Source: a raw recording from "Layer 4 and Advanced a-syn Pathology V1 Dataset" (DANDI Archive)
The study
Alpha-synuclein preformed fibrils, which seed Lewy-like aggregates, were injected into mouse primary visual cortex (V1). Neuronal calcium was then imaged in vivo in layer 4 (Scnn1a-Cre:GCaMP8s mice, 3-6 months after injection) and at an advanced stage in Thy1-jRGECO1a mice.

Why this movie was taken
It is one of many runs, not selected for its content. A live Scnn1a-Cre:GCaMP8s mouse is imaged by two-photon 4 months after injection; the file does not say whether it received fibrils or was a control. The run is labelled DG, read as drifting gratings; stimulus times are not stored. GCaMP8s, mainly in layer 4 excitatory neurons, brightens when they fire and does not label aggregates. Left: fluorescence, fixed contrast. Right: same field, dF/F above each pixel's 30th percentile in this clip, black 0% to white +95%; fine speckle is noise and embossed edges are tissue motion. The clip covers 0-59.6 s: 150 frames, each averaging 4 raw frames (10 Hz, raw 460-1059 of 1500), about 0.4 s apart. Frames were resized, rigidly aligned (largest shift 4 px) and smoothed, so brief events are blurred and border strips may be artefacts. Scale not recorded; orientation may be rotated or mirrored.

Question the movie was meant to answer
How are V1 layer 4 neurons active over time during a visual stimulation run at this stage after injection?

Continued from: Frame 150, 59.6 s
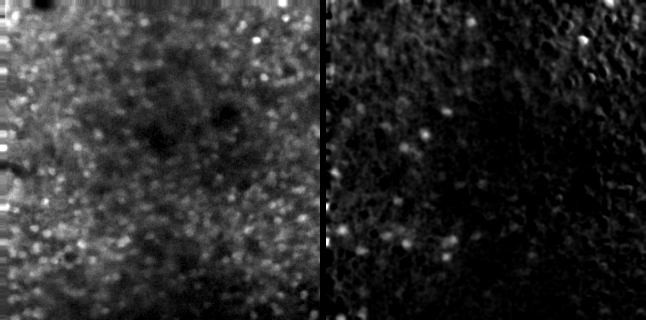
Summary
Layer 4 excitatory neurons normally receive thalamic drive, amplify it through recurrent excitation and are restrained by inhibition. GCaMP8s reports their spiking through calcium entry. Here the network fired sparsely: of about 300 distinguishable somata, 1 to 2% on average stood well above their surroundings at any moment and about 7% at the busiest, 42.4 s, with turnover over seconds.

Most bursts lasted under two seconds, but some cells stayed bright far longer, one from 29.6 to 38.0 s and another from 39.2 to 47.6 s, with repeated peaks that suggest repeated spiking. Local groups sometimes joined together, around a small gap at 2.0 to 3.2 s and on one side at 27.6 s.

The haze of dendrites and axons swung between raised and quiet states with a period close to 4.0 s through the whole clip. Clear lows fell near 0.0, 4.4, 12.8, 16.0, 20.4, 24.0, 28.4, 32.0, 40.8, 44.4, 48.0, 52.4 and 56.0 s; those due near 8 and 36 s were weak. Each low usually ended in a fast rise, up to 30% in 0.4 s, over the whole field. These swings did not follow measured tissue movement, and the cell pattern stayed sharp in the lows, so focus is unlikely to be their main cause.

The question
The movie answers this partly. It shows that layer 4 neurons are active four months after injection, sparsely and in changing, scattered subsets, on top of a shared 4 s rhythm. Sharp rises of single somata cluster in the first 1.6 s of each cycle, even after the surrounding haze is subtracted. The frames at 20.4 and 44.0 s are the best evidence for selective firing, because a few somata are bright while the haze is low. Movement makes 35.6 to 37.2 s and 59.2 to 59.6 s poor evidence.

Five other grating runs, from this mouse and three others, show a rhythm of about 4 s too, weakest in one. A period shared between animals points to an outside pacemaker, most probably the grating sequence. Stimulus times are still needed to prove this or reveal tuning. The movie cannot show an effect of synuclein: treatment is unknown for every animal and aggregates are unlabelled.

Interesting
1. Shared activity repeats about every 4.0 s. I am confident of the rhythm and fairly confident that the stimulus sets it; arousal or movement locked to each stimulus could contribute. Which part of the cycle is grating and which is blank is unknown. Stimulus times, running and pupil records, and a calcium-independent red label would settle this.

2. A few neurons stayed bright for eight seconds or more, across about two cycles, while others burst briefly. They could have broad tuning, unusually strong drive, weak inhibition or slow calcium clearance. I am fairly sure of the persistence, not its cause. Spike inference, blank-screen runs and targeted electrical recording would help, then comparing such cells between fibril and control mice.

3. Neighbours sometimes fired together, as two adjacent cells did at 36.0 s and another pair at 40.8 s. Yet two touching somata began almost 3 s apart, at 39.6 and 42.4 s, so contact does not guarantee shared firing. Confidence in any rule is low. Neuropil-corrected correlations against distance, tested over all runs with shuffled controls, would tell.

